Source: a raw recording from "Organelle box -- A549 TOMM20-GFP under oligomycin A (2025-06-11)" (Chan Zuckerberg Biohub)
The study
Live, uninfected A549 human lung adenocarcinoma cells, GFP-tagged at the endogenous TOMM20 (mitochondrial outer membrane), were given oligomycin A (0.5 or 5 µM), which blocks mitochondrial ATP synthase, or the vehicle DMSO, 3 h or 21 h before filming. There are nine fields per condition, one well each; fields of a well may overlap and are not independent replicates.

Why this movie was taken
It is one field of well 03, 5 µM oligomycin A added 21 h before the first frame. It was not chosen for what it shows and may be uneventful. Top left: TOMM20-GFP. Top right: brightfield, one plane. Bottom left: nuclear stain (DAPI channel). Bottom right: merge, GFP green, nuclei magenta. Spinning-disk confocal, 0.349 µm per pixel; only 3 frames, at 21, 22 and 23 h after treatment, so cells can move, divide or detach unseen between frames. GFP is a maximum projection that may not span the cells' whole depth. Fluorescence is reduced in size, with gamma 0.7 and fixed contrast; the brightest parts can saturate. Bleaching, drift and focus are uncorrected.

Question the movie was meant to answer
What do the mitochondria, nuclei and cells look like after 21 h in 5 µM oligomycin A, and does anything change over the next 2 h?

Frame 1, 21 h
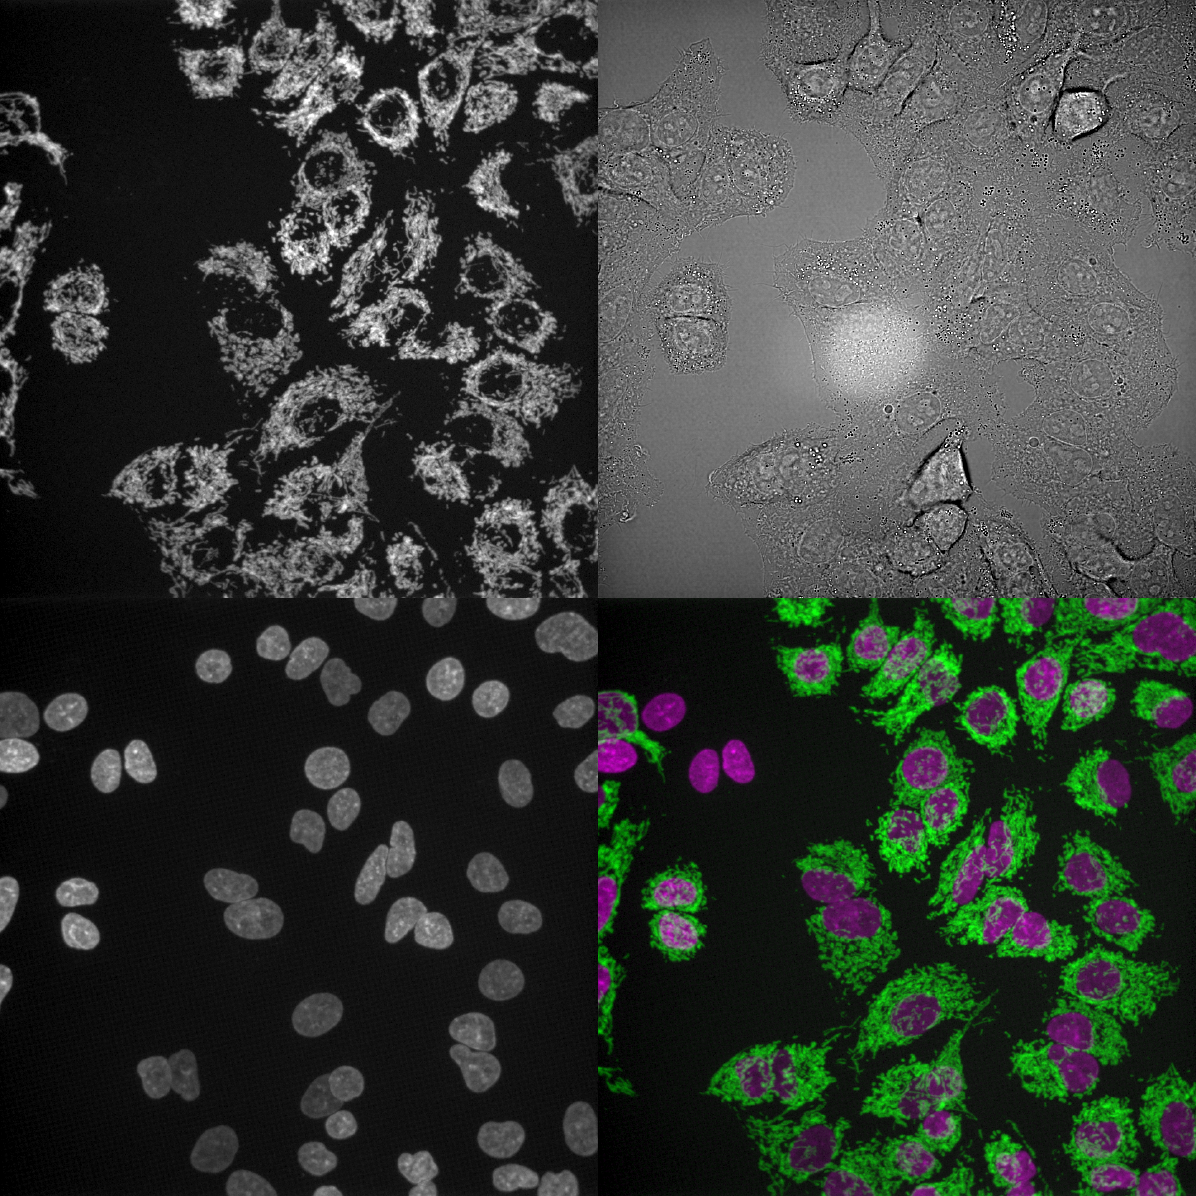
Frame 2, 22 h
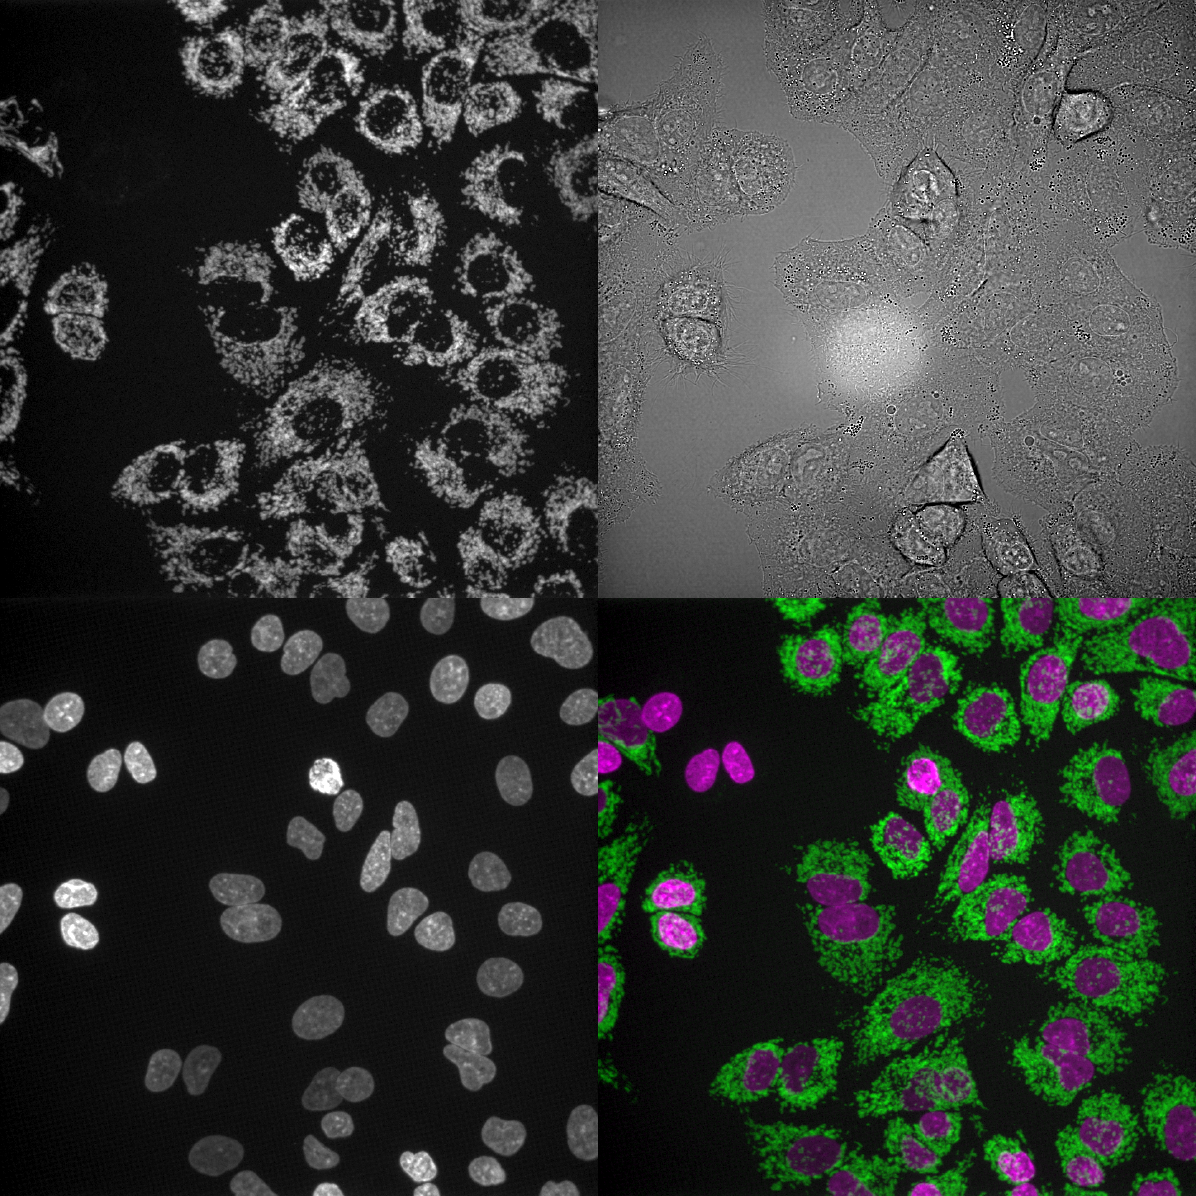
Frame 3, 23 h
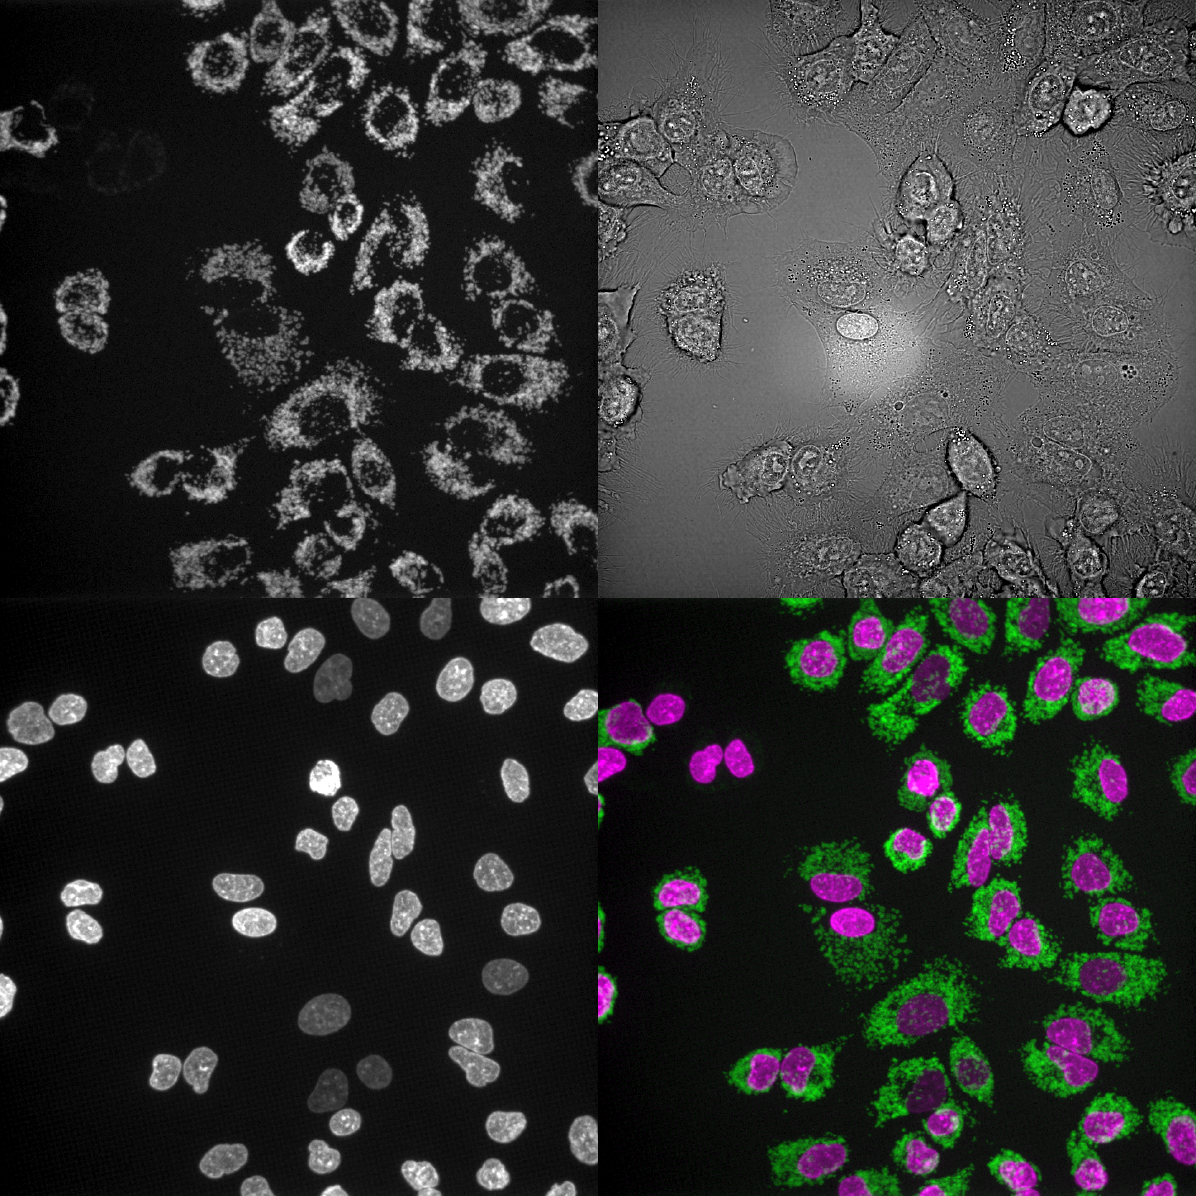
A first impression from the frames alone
Nuclear dye splits into two states: most nuclei brighten and converge, while about five exclude further dye. Frames: at 21 h adjacent nuclei differ in stain (the lower-left touching pair, and the upper-left dim nucleus beside bright ones). By 23 h most initially dim members have caught up, whereas about five nuclei stay near their 21 h level and mostly keep their size. Several of these belong to cells that stay spread. Low stain at 21 h only partly predicts staying dim, because other dim nuclei brighten. Knowledge: DAPI/Hoechst-type dyes are limited by the plasma membrane and removed by ATP-driven ABC transporters, and A549 populations can contain dye-excluding cells. Inference: each cell may cross a threshold at which efflux or the membrane barrier fails, and the dim cells have not crossed it. The dye would then serve as an accidental single-cell readout of energy or membrane state.

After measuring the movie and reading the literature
Nuclear dye surges in most cells, not all
While being filmed, 25 of 33 tracked lung-cancer cells gained at least half as much nuclear dye again and 5 stayed dim; 16 of 25 cells in one field given no drug did the same, so the drug is not required and the cause is untested.

A nuclear dye in a living cell reflects leak in, pumping out and binding to DNA. The tests that would say which of these changed (impermeant dye, efflux blocker, ATP sensor, light-dose series) do not exist in this dataset, so the cause is untested. What can be seen is the change itself.

In the main movie the typical nucleus barely alters from 21 to 22 h (0.177 to 0.197) and reaches 0.383 by 23 h. Of 33 cleanly tracked nuclei, 25 rise more than 1.5-fold and five rise less than 1.2-fold; a core-only measure gives 28 and four. At 23 h five nuclei lie below 0.17 and none between 0.17 and 0.25. Hold-outs are as sharply focused as their neighbours. The first reader therefore saw a real contrast. Yet the overall spread widens instead of converging, the fold change is continuous, and two states are clear in mean stain but weak or absent in integrated stain (+5.0 here, -0.6 in the second 5 µM field, -0.1 in DMSO 3 h). If the nuclear panel is a projection, a rounding nucleus could supply part of the increase.

The controls change the meaning. Vehicle cells begin near 0.12, so dim is ordinary. The second 5 µM field repeats the surge (27 of 45), 0.5 µM surges earlier (23 of 24), and DMSO 21 h is mostly quiet (4 of 20). But DMSO 3 h surges with hold-outs as well (16 of 25; five of 25 do not). Oligomycin is not required; with one field per vehicle well, whether it sensitises cells cannot be judged.

Two ideas that I first favoured did not survive. By eye mitochondria fragment in dim and bright cells alike, but skeleton length falls in 23 of 28 brightened cells and only three of five hold-outs, and a second measure disagrees. And 5 µM 3 h cells, which bleb and whose nuclei shrink without brightening (1 of 22 rise), also lose most GFP signal (0.412 to 0.091), so depth may hide a rise. Rupture is not excluded: 22 of 28 brightened cells keep more than half their perinuclear GFP, six do not. Imaging stress is my preferred trigger, by inference only, and the quiet DMSO 21 h field speaks against it as a sole cause.

The nearest known work is the ABCG2-linked dim minority of A549 cells, measured by flow cytometry (PMC5113006), with regulated Hoechst 33258 entry in cervical cancer cells as a second parallel (PMC7948979). What remains is a filmed step in stain within single A549 cells, without a mechanism. The practical caution, for these six fields, is not to read nuclear stain as DNA content or as an oligomycin effect. The record does not name the dye.

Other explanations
1. ATP loss stops ABC-transporter efflux (first reader's idea), about 20%. For: A549 cells have an ABCG2 side population. Against: DMSO 3 h surges; 0.5 µM surges an hour before 5 µM; 5 µM 3 h does not surge, although it starts bright (0.263). No inhibitor or ATP data.
2. Plasma-membrane rupture, about 20%. For: GFP falls in 26 of 28 brightened cells, and 6 of 28 lose more than half; one nucleus saturates by 22 h. Against: 22 of 28 keep more than half. No impermeant dye, so not excluded.
3. Calcium- or voltage-driven dye entry as shown for Hoechst 33258 through KCa3.1 in propidium-negative cervical cancer cells, about 15%. Compatible, untested.
4. Rounding, compaction or projection depth, about 15%. Against: area 0.96x with 1.7x integrated stain; 5 µM 3 h nuclei shrink to 0.59x without brightening. That last control is weak: GFP there falls from 0.412 to 0.091, so those nuclei may have risen out of the imaged depth or bleached. Fold follows shrinkage in the main movie (rho -0.44, p 0.011), not in the second 5 µM field (0.06).
5. Slow dye loading alone, about 10%. Against: an hour of near-constancy then a step, at different hours. Dosing time is not recorded.
6. Focus, display or DNA content, under 5%: see artefact checks.
Shares overlap because more than one may act.

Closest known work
Nearest, opened by passages: PMC5113006. A549 cells, Hoechst 33342; a side population of about 18-20% stains dimly through ABCG2, and sorted clones regrow both states. Same: cell line, dim minority. Differs: flow cytometry, no time course of one cell, no oligomycin. Left as new: a filmed step in stain within single A549 cells, cause unknown.
PMC7948979 (passages): calcium-triggered Hoechst 33258 uptake through KCa3.1 in a fraction of cervical cancer cells, propidium-negative. Same: live cells abruptly accumulate dye while others do not. Differs: cell type, known trigger, 20 min.
PMC6123973 (passages): live integrated Hoechst signal tracked for 3 h to saturation in H322 cells; efflux named as a source of variation.
PMC3599614 (passages): Hoechst time-lapse with propidium in neurons; the passages read did not describe an intensity switch.
PMC11468280 (passages): Hoechst toxicity and phototoxicity limits at far lower dose.
PMC5097359, PMC2247179 (abstracts only): Hoechst efflux in glioma and lung cancer cells.

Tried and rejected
Oligomycin specificity: rejected by DMSO 3 h (16 of 25). Separation from mitochondrial fragmentation: seen by eye in a check, not upheld by skeleton length, which detects the change over all 33 cells (66.8 to 40.6 px, p 0.0004) but not in the five hold-outs (67.0 to 57.7); a coherence measure fell by 22 h in 5 of 5 hold-outs and 17 of 28 brightened cells but recovered by 23 h, so the measures disagree. Separation from blebbing: weakened, since GFP loss in 5 µM 3 h suggests loss of depth or signal. Focus: edge widths equal. An edge ratio in a check was biased by the fixed threshold and dropped. Field position: weak in the main movie. Initial stain predicting fold: absent in four of five fields, strong negative in 0.5 µM (rho -0.85). Bimodal fold change: no in the main movie (-5.2), yes in the second 5 µM field (+7.8) and DMSO 3 h (+8.8). Bimodal integrated stain: +5.0 main, -0.6 second field, -0.1 DMSO 3 h.

